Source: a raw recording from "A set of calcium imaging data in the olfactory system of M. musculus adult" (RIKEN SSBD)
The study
In vivo two-photon GCaMP imaging of sensory neurons, their axon terminals in glomeruli, and mitral/tufted cells in adult mice, comparing activity during nasal airflow and during odors at several dilutions.

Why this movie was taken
It is one trial of a series that includes odor and increased-airflow trials. The odor is amyl acetate 1:2000 (inferred from the file label), under artificial sniffing, one cycle per 0.6 s (inferred). The field is olfactory bulb glomeruli, probably mitral/tufted cell dendrites (inferred); the GCaMP variant is not recorded. Both panels show the same 425 x 24 µm strip. Top: gray fluorescence. Bottom: dF/F against the mean of 36-41 s; black no change, red +30%, yellow +80%, white +150% or more, blue -25%, cyan -50%. It has 277 frames, 0.101 s apart, each the mean of 3 scans, from 36.0 to 63.8 s of a 70 s recording. Stimulus times are not recorded; onset near 43 s is inferred from sampled trials of the series, and the offset is unknown. The dF/F is blurred (4 µm), detector offset is not subtracted, and motion and bleaching are not corrected. No breathing trace is supplied.

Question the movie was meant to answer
Does fluorescence in this strip change around the inferred odor time, and if so where, in which direction, and with what timing relative to the sniff cycle?

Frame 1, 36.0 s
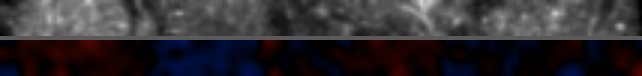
The strip crosses glomeruli of the mouse olfactory bulb, in each of which axons of sensory neurons expressing the same odorant receptor excite the dendritic tufts of mitral and tufted cells. The GCaMP here probably sits in those tufts, so its fluorescence follows calcium entering during synaptic drive and spiking. Periglomerular and short-axon cells, unlabelled if that is right, can inhibit the tufts, so odor could raise calcium in one glomerulus and lower it in another. In other work, nasal airflow alone also drives many sensory neurons, which respond to pressure as well as odor, and the bulb inherits a sniff rhythm. The trial asks how amyl acetate changes activity already shaped by artificial sniffing.

Now, about 7 s before the inferred odor onset, the tissue is near its resting level. Dense neuropil at one end, probably a glomerulus, ends at a dark gap that may be a vessel or a border between glomeruli; farther along, a bright branching process resembles a dendrite. The first neuropil sits slightly above its baseline mean and its neighbour slightly below, both by modest amounts. Such opposite offsets could reflect airflow-locked or spontaneous activity, but one frame cannot separate these from noise or tissue motion.

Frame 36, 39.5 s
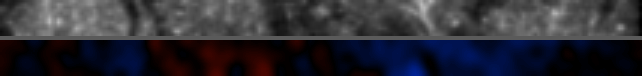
Before the inferred odor onset, the tufts already follow a faint rhythm at the inferred sniff period, on top of slower drifts, with no lasting activation. The first glomerulus and its neighbour each swing by about 2% every 0.6 s, peaking at different times in the cycle, as expected if airflow drives sensory axons of different receptors at different sniff phases. Their swapped offsets partly sample these unequal phases: the first region is near or just below its mean, while its neighbour has been released from its low level of 37-38 s and pulsed to about +10% at 39.1 s before easing to about +3%.

The dendrite-like process and the neuropil beside it show slower waves, high at 36.2 s (about +16%) and again at 37.4-38.0 s, then below their mean from about 38.3 s. These waves last longer than one sniff, so they are probably spontaneous changes in excitation and inhibition. They cover one whole stretch of neuropil, which suits a shared glomerular drive, although a small focus shift there cannot be excluded. An odor response must exceed or outlast this background.

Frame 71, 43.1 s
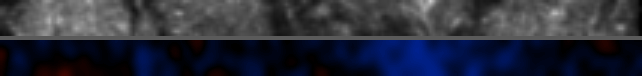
At the inferred odor onset the tufts still show only background activity, with no clear odor response. The first glomerulus gives small pulses at about 40.6, 41.2 and 41.8 s, each +3% to +5% with a return below baseline between them, so its rise here is a train of airflow-paced pulses rather than one swell. Its neighbour pulses too, at about 40.3, 40.8, 42.1 and 42.6 s, reaching about +4% roughly 0.2 s before or 0.4 s after the first glomerulus within the cycle. Each rhythm stops at the dark gap, which fits separate drive to two glomeruli by axons of different receptors better than a field-wide brightness change. Both began before the inferred onset.

Around the dendrite-like process, the signal regains its mean briefly at 39.8 s, then sinks to about -15% at 42.4 s and partly eases to about -10% by 43.1 s. Reduced excitation or inhibition by periglomerular cells could lower calcium there, though a small focus shift remains possible. Its early waves also lifted the baseline mean, exaggerating the drop. Since the drop predates the inferred onset, it cannot yet be called odor-evoked suppression.

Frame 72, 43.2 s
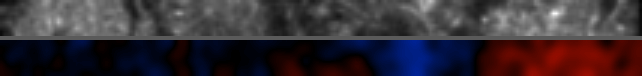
The tufts of the glomerulus at the far end, beyond the dendrite-like process, have just been driven together: within one 0.1 s frame their GCaMP signal went from at or slightly below baseline to clearly above it, though still short of +30%. The rise fills about 110 µm of neuropil and stops sharply at its border with the process, which stays below its mean, while the first glomerulus and its neighbour remain near baseline. The neuropil brightens in place, so a field-wide light change or simple shift explains this poorly.

A synchronous start confined to one territory fits a volley of glutamate from sensory axons sharing one receptor, probably amplified by external tufted cells, as known from other work. The timing matches the inferred odor onset, making this the first candidate amyl acetate response. A single inhalation-driven burst could look the same, so persistence or repetition over later sniffs must decide.

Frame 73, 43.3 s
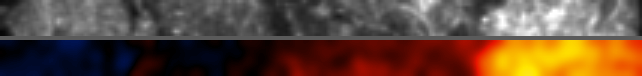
The tufts of the far-end glomerulus are still being strongly recruited: in the next 0.1 s their GCaMP signal climbs from about +15% to about +65% to +70% across most of the neuropil. So fast a rise across one territory probably reflects calcium entry through NMDA receptors and voltage-gated channels as mitral and tufted cells fire together; their shared excitation and electrical coupling, known from other work, would help synchronize them.

The dendrite-like process and about 130 µm of neuropil beside it now join one frame later and more weakly, moving from below or near baseline to about +10%. The rise is fairly even rather than fading steadily with distance, so weaker drive of another glomerulus or of tufted cell dendrites is more likely than scattered light alone. It also argues against odor-evoked suppression of the process at this moment. The first glomerulus stays slightly below its mean and its neighbour near baseline, so recruitment is selective. All this lies within one inferred sniff, so persistence remains untested.

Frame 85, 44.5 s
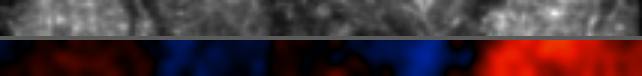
The far-end glomerulus has fired one dominant burst and is now recovering, probably with a weaker second volley on the way down. Its tufts peaked near 43.5 s at about +120% to +140% on average, with the brightest patches at +150% or more. The fall then paused for about 0.2 s near 43.9 s, at about +80% to +100%, roughly one inferred sniff into the response, before dropping to about +25% by 44.5 s. The same pause appears faintly around the dendrite-like process, so a second inhalation probably added a smaller load. The signal took about 0.7 s to halve from its peak but only about 0.35 s after the pause, as calcium was cleared and GCaMP let it go. Receptor adaptation in the nose, terminal depression or periglomerular feedback may have cut the later drive.

The dendrite-like process and its neuropil peaked together with the burst, at about +20% to +50%, and had lost up to about half by 43.7 s, which fits weaker, briefer drive. The process is now back near -10%, as before onset, so this is not clear new suppression.

The first glomerulus has joined late: it reached about +17% at 44.2 s, some three times its largest earlier pulse, and fell to +5%. Its neighbour meanwhile slipped to about -4% without the small pulses it gave before onset, perhaps the start of inhibition.

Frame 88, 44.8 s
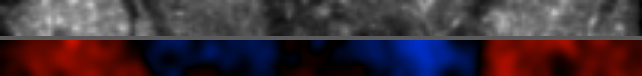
The first glomerulus is being driven again as the far-end one recovers. Its tufts climb over 0.3 s from about +5% to about +14% across most of their width, one inferred sniff after the 44.2 s pulse. This suits inhalation-locked drive now larger than before onset, when its pulses rarely passed +5%, so odor probably adds to the airflow input, although two pulses cannot yet show lasting locking.

The far-end tufts fall from about +27% to about +11%, with one patch nearly at baseline. Calcium is still clearing, and any volley from the third sniff was too small to do more than slow the fall briefly near 44.5 s, so the drive to these tufts is now far weaker than at the burst.

The dendrite-like process sinks from about -11% to -15%. Periglomerular inhibition could lower its calcium, but it was as low at 42.4 s, before onset, and its baseline is inflated. The neighbour of the first glomerulus stays about 4% to 5% below its mean. The opposite directions argue against a field-wide brightness change.

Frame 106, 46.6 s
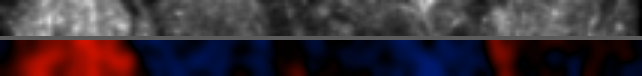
Two glomeruli now pulse once per inferred sniff, each at its own phase. The first glomerulus peaks at 44.8, 45.4, 46.0 and 46.6 s, reaching about +14% to +22%, and falls to about +6% to +13% between. The far-end tufts, settling from the burst, peak at 45.2, 45.8 and 46.4 s at about +9% to +13% and return to about baseline between, some 0.2 s ahead of the first glomerulus. So the far-end glomerulus gives no second burst, but inhalation still drives it weakly. Different sniff phases in different glomeruli are known from other work and fit axons of different receptors responding to airflow and odor with different delays.

The neighbour of the first glomerulus does the opposite: it stays about 4% below its mean and its own sniff pulses have nearly vanished. Loss of ongoing airflow-driven activity in one glomerulus, while those around it pulse more strongly, is best explained by odor-evoked inhibition, probably through periglomerular or short-axon cells. Small tissue movement may add to the pulses, but it would not silence one glomerulus up to its borders.

The strip beside the process stays clearly raised. The process's dip has eased from about -17% to -7%, arguing against growing suppression there.

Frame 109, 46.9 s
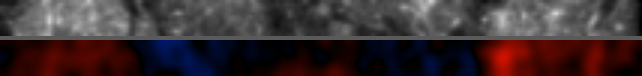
The far-end tufts are receiving another small inhalation volley, the next in their series after 45.2, 45.8 and 46.4 s. Their GCaMP signal, at or slightly below baseline at 46.7 s, starts up at 46.8 s and reaches about +9% almost throughout at 46.9 s, while the strip beside the process climbs to just over +20%. Coming at the same 0.6 s spacing, and about six inferred sniffs after the 43.2 s onset, this fits a modest volley onto tufts whose receptors have adapted, or which are restrained by depressed terminals or periglomerular inhibition.

The first glomerulus meanwhile falls from about +19% to +8%, completing another pulse, while the dendrite-like process and nearby neuropil return toward baseline. The apparent opposition between the two glomeruli is a delay: the far-end pulse leads by about 0.2 s, so one rises as the other falls. That lag, and the rise of the whole far-end territory in place, favour separate sniff phases over a simple see-saw of focus, although small movement may still contribute.

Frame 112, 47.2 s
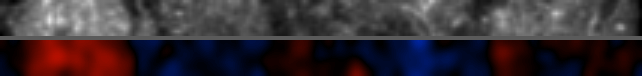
The far-end tufts complete their small pulse and fall back within the sniff. Their signal tops out near +11% at 47.0 s, with the strip beside the process near +24%, and by 47.2 s most of the territory is at baseline and the strip near +8%. A small, brief calcium load can clear faster than the large burst, whose fall was also slowed by at least one further volley, so the quick return is compatible with weak inhalation drive. It does not by itself point to movement.

The first glomerulus meanwhile climbs to about +15%, its fifth peak at 0.6 s spacing since 44.8 s, so its rhythm matches the inferred sniff cycle closely and again follows the far-end peak by about 0.2 s. The dendrite-like process dips from about -2% to -8%, falling nearly with the far-end tufts rather than against the first glomerulus. The neighbour of the first glomerulus stays a few percent below its mean without a comparable pulse. Each glomerulus thus keeps its own timing, as different receptor inputs and local inhibition would produce.

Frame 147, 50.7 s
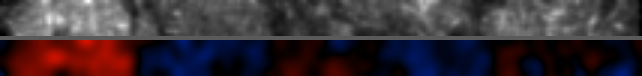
The first glomerulus remains the most active part of the strip, driven in pulses through each inferred sniff. Its tufts peak about every 0.6 s, mostly at +14% to +18% with a weaker pulse of +9% at 50.1 s, and fall to between about +10% and +2% in between, so even the troughs usually stay above baseline. The elevation ends sharply at the dark gap. Before onset its pulses swung around zero and rarely passed +5%, so an unchanging airflow rhythm is not enough; sustained odor drive enlarging the inhalation pulses is the simplest explanation.

The far-end tufts also keep pulsing, to about +5% to +8% with troughs of about -2% to -6%, without any return of their burst, consistent with adapted or inhibited drive. Their pulses are larger than before onset and still lead the first glomerulus by about 0.2 s. The neighbouring glomerulus stays about 4% below its mean with hardly any rhythm, now for over 6 s, which strengthens the case for odor-evoked inhibition of its airflow-driven activity. The dendrite-like process pulses between about -6% and -16%; its pre-onset dips and inflated baseline leave suppression there unproven.

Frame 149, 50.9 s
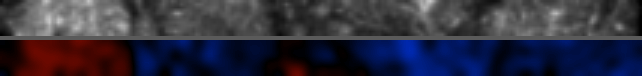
The first glomerulus is in the falling phase of another sniff-locked pulse. Its tufts fall from about +17% to about +10% over 0.2 s, yet stay above baseline up to the dark gap. The peak at 50.7 s keeps the 0.6 s spacing running since 44.8 s, to within a frame, so inhalation-linked pulses riding on a raised level fit well.

The far-end tufts, which peaked at 50.5 s, slip from near baseline to about -6%, and the dendrite-like process falls from about -6% to -11%. All three therefore fall together here, although the far end and the first glomerulus often moved oppositely at other moments. A fixed lag explains both: the far-end pulse runs about 0.2 s ahead and the process lies between, so their falling phases overlap for part of each cycle. Separate sniff phases account for this more simply than a see-saw focus shift. The neighbouring glomerulus stays near -5% and barely changes, which argues against uniform dimming and shows that its suppression continues through the cycle.

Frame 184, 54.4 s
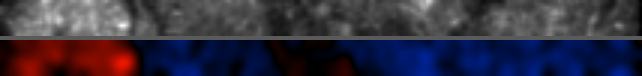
The first glomerulus keeps firing one pulse per inferred sniff while the rest of the strip is much less active. Its tufts peak at about 51.3, 52.0, 52.5, 53.2, 53.8 and 54.4 s, at about +14% to +21%, and fall to about +6% to +8% between, with no steady climb. The raised level still ends near the dark gap. A spot at the glomerulus's edge is stronger than the rest, reaching about +26% at 53.8 s and +20% at 54.4 s; it may be one dendritic branch with stronger local calcium entry, or a structure moving slightly into focus.

Input that has lasted more than 10 s without fading contrasts with the far-end glomerulus, whose pulses continue but whose average has sunk slightly below baseline, with peaks of at most about +6% and troughs to -9%. Different receptors may adapt to different degrees, or the first glomerulus may be less restrained by local inhibition. The neighbour stays about 3% to 4% below its mean, with little rhythm. The dendrite-like process, still below its mean, partly recovers to near 0% at the peaks of its pulses after 53.5 s, which argues against deepening suppression.

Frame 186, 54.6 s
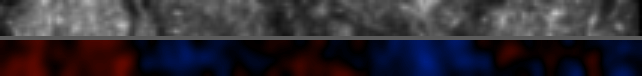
The first glomerulus passes from the top of one pulse to its trough, losing more than half of its calcium signal within a sniff. Its tufts fall from about +14% to about +6% in 0.2 s. The spot at its edge drops from about +20% to +8%, so it rises and falls with the glomerulus around it rather than on its own; that fits a strongly driven branch, although a small focus shift could accentuate it. Falling inhalation drive at this point in the cycle is the simplest reading, since the same fall has recurred every 0.6 s.

The far-end tufts meanwhile rise from about -9% to around baseline, the start of their next small pulse, far short of their burst. They trough and recover before the first glomerulus does, keeping the lead of about 0.2 s seen earlier, so the opposition between them again reflects different sniff phases. The dendrite-like process reaches its own trough, about -12%, between the two and stays below its mean.

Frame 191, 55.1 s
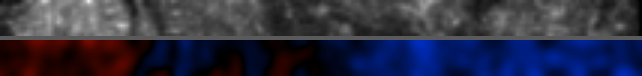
The far-end tufts and the dendrite-like process each fall from a pulse peak, while the first glomerulus completes another pulse. The far-end tufts go from about +2% at 54.7 s to about -11% by 55.1 s, slightly below the deepest trough of their recent pulses, which was about -9%. The process regains its mean at 54.8 s, then drops to about -13%, the usual depth of its own troughs. Both losses can therefore be the falling side of sniff-locked pulses, though the far end has gone a little further than before.

Withdrawal of drive or inhibition could explain that extra loss in the far-end tufts. Fine far-end texture softens somewhat as it dims, so a small focus shift or uneven dimming of bright structures may contribute, and one sniff cannot decide.

The first glomerulus reaches about +14% at 54.8 s, with its edge spot near +18%, then falls to about +7%, so it still receives its sniff-paced drive. Its neighbour is at about -2%, slightly less depressed than over the preceding seconds.

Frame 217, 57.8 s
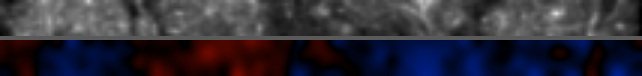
The glomeruli change together from about 55 s in a way that suggests the odor has stopped. The far-end tufts keep falling to about -16% at 55.4 s, below any level since the movie began, lose their sniff pulses, and recover only gradually to about -5% by 57.8 s. This undershoot lasts more than 2 s and is confined to their territory, so it is probably an after-inhibition of cells that odor had driven, or a loss of ongoing airflow drive while receptors recover; texture changes somewhat, so slight movement may add to it.

The first glomerulus outlasts this, still pulsing to about +12% at 55.6 and 56.1 s, then to +7% at 56.7 s and +2% at 57.3 s, and is at or just below baseline by 57.8 s. A fading of its drive over two to three seconds fits odor clearing slowly from the nose.

The neighbouring glomerulus is released in turn: it returns to its mean near 55.9 s after about 11 s below it, and pulses to about +8% at 57.7 s, probably because the inhibition on its airflow-driven activity has lifted. That one glomerulus recovers as others lose drive argues against bleaching or one focus shift. The dendrite-like process stays about 9% to 14% below its mean.

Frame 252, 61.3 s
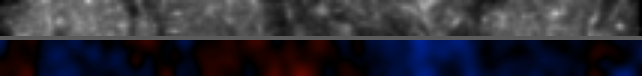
The tufts settle back toward their pre-odor state. The first glomerulus no longer shows raised activity: it gives only small pulses, to about +3% and +5% at 58.0 and 58.6 s and about +1% at 59.1 and 59.7 s, resembling its airflow rhythm before onset, and then lies 2% to 4% below its mean. The neighbouring glomerulus again pulses with the sniffs, to about +3% to +6%, strongest on the side away from the dark gap, so its airflow-driven activity has returned.

The far-end tufts climb from about -5% to baseline at 59.0 s, touch about +5% at 60.1 s and stay within a few percent of baseline, so their undershoot lasted roughly 4 s and has ended without a new burst. The dendrite-like process drops to about -15% at 60.6 s and then eases, but it has made such dips since before the odor, so periglomerular inhibition, spontaneous activity and slight movement all remain possible. Nothing here resembles a renewed odor response.

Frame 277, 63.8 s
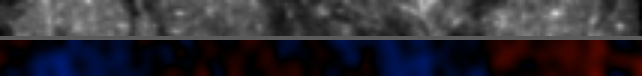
The strip ends close to its pre-odor state. The first glomerulus lies about 1% to 5% below its mean from 61.3 to 63.8 s, with almost no pulses, so its odor-period drive is gone and a slight after-inhibition or drift remains. Bleaching is an unlikely cause, because the far-end tufts are back at baseline after the same exposure.

The neighbouring glomerulus rises to about +7% at 62.0 s and +9% at 62.5 s, with smaller peaks near 63.0 and 63.6 s. These follow the sniff spacing on top of a slower swell, as its pre-odor activity did, so airflow drive with some spontaneous excitation fits better than a late odor response.

The far-end tufts stay within about 4% of baseline, ending near +4%, with no further undershoot or burst. The dendrite-like process dips to about -15% at 62.4 s and partly recovers to about -3%, another of the slow dips it made before onset. The far-end burst at 43.2 s, the long pulsing elevation of the first glomerulus and the quiet period of its neighbour are therefore the changes that stand out from this background; the process shows no convincing odor suppression.

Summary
In each olfactory bulb glomerulus, sensory axons sharing one receptor excite mitral and tufted dendritic tufts, while local interneurons restrain them. GCaMP, probably in those tufts, reports the resulting calcium entry. Before onset the first glomerulus and its neighbour already pulse by about 2% every 0.6 s, each at its own phase. At 43.2 s the far-end glomerulus brightens throughout, averaging about +120% to +140% near 43.5 s. The neuropil around the dendrite-like process joins at 43.3 s, reaching about +20% to +50%. The far-end signal falls with a pause near 43.9 s, probably a weaker second volley, then shrinks to small pulses once per sniff until about 55 s. The first glomerulus is raised from about 44 s to 56.7 s, pulsing to about +14% to +22%. Its neighbour instead loses its pulses and sits about 4% below its mean from about 44 to 55 s. From 55 s the far-end tufts undershoot to about -16% and recover over some 4 s, the first glomerulus fades, and the neighbour resumes pulsing. These joint changes suggest odor offset near 55 s.

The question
Yes. Fluorescence changes near the inferred odor time, differently in each territory. It rises abruptly in the far-end glomerulus and more weakly beside the process (43.2-43.5 s), and rises later and for longer in the first glomerulus (about 44-56.7 s). It falls modestly in the neighbour (about 44-55 s), with loss of its sniff rhythm, which is the best case for suppression. The process shows no convincing suppression, because its dips begin before onset and its baseline is inflated. The rhythm has a period of 0.60 s. During odor the far-end pulses lead those of the first glomerulus by about 0.2 s, and they come about 0.1 s earlier in the cycle than before onset, although the weak early rhythm makes that shift uncertain. Movement in the plane is small and whole glomeruli scale in place, so movement alone explains these pulses poorly, though slight focus changes may contribute. In the increased-airflow trial the far end shows no comparable burst (about +15%), the first glomerulus shows no sustained rise, and the neighbour rises to about +30%. This supports an odor cause, but one trial of each, without stimulus times or a breathing trace, leaves causation and absolute sniff phase unproven.

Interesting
1. The far-end tufts fire one large burst, then only small pulses, although sniffing and probably odor continue. After 30 s of odor, habituation in excitatory glomerular signals was traced to adaptation of sensory neurons rather than their terminals [PMC4585128]; periglomerular inhibition is an alternative on this shorter scale. I am confident of the burst and unsure of the cause. Imaging sensory terminals and tufts together, with odor delivery recorded, would separate these.

2. The first glomerulus stays driven for about 12 s while its immediate neighbour, which increased airflow excites, falls silent. This suggests that odor recruits inhibition that removes airflow-driven activity from a glomerulus the odor does not excite. Suppression of some mitral and tufted glomeruli that grows as others are excited more strongly is known in awake mice [PMC11908152]. Confidence in the silencing is moderate to high; the circuit is a guess. Repeated odor trials with short-axon or periglomerular cells silenced would test it.

3. The glomeruli keep different sniff phases, and the far-end phase probably advances during odor. Glomerulus-specific airflow rhythms whose phase is shifted by odor have been reported [reviewed in PMC12506969]. Confidence is moderate for the phase difference and low to moderate for the shift. Trials aligned to a recorded sniff would test both.

4. The far-end undershoot after 55 s could be inhibition after odor offset or lost airflow drive during receptor recovery. Its timing is clear; its cause, and a possible small contribution from focus, are not. Varying odor duration would show whether it follows offset.

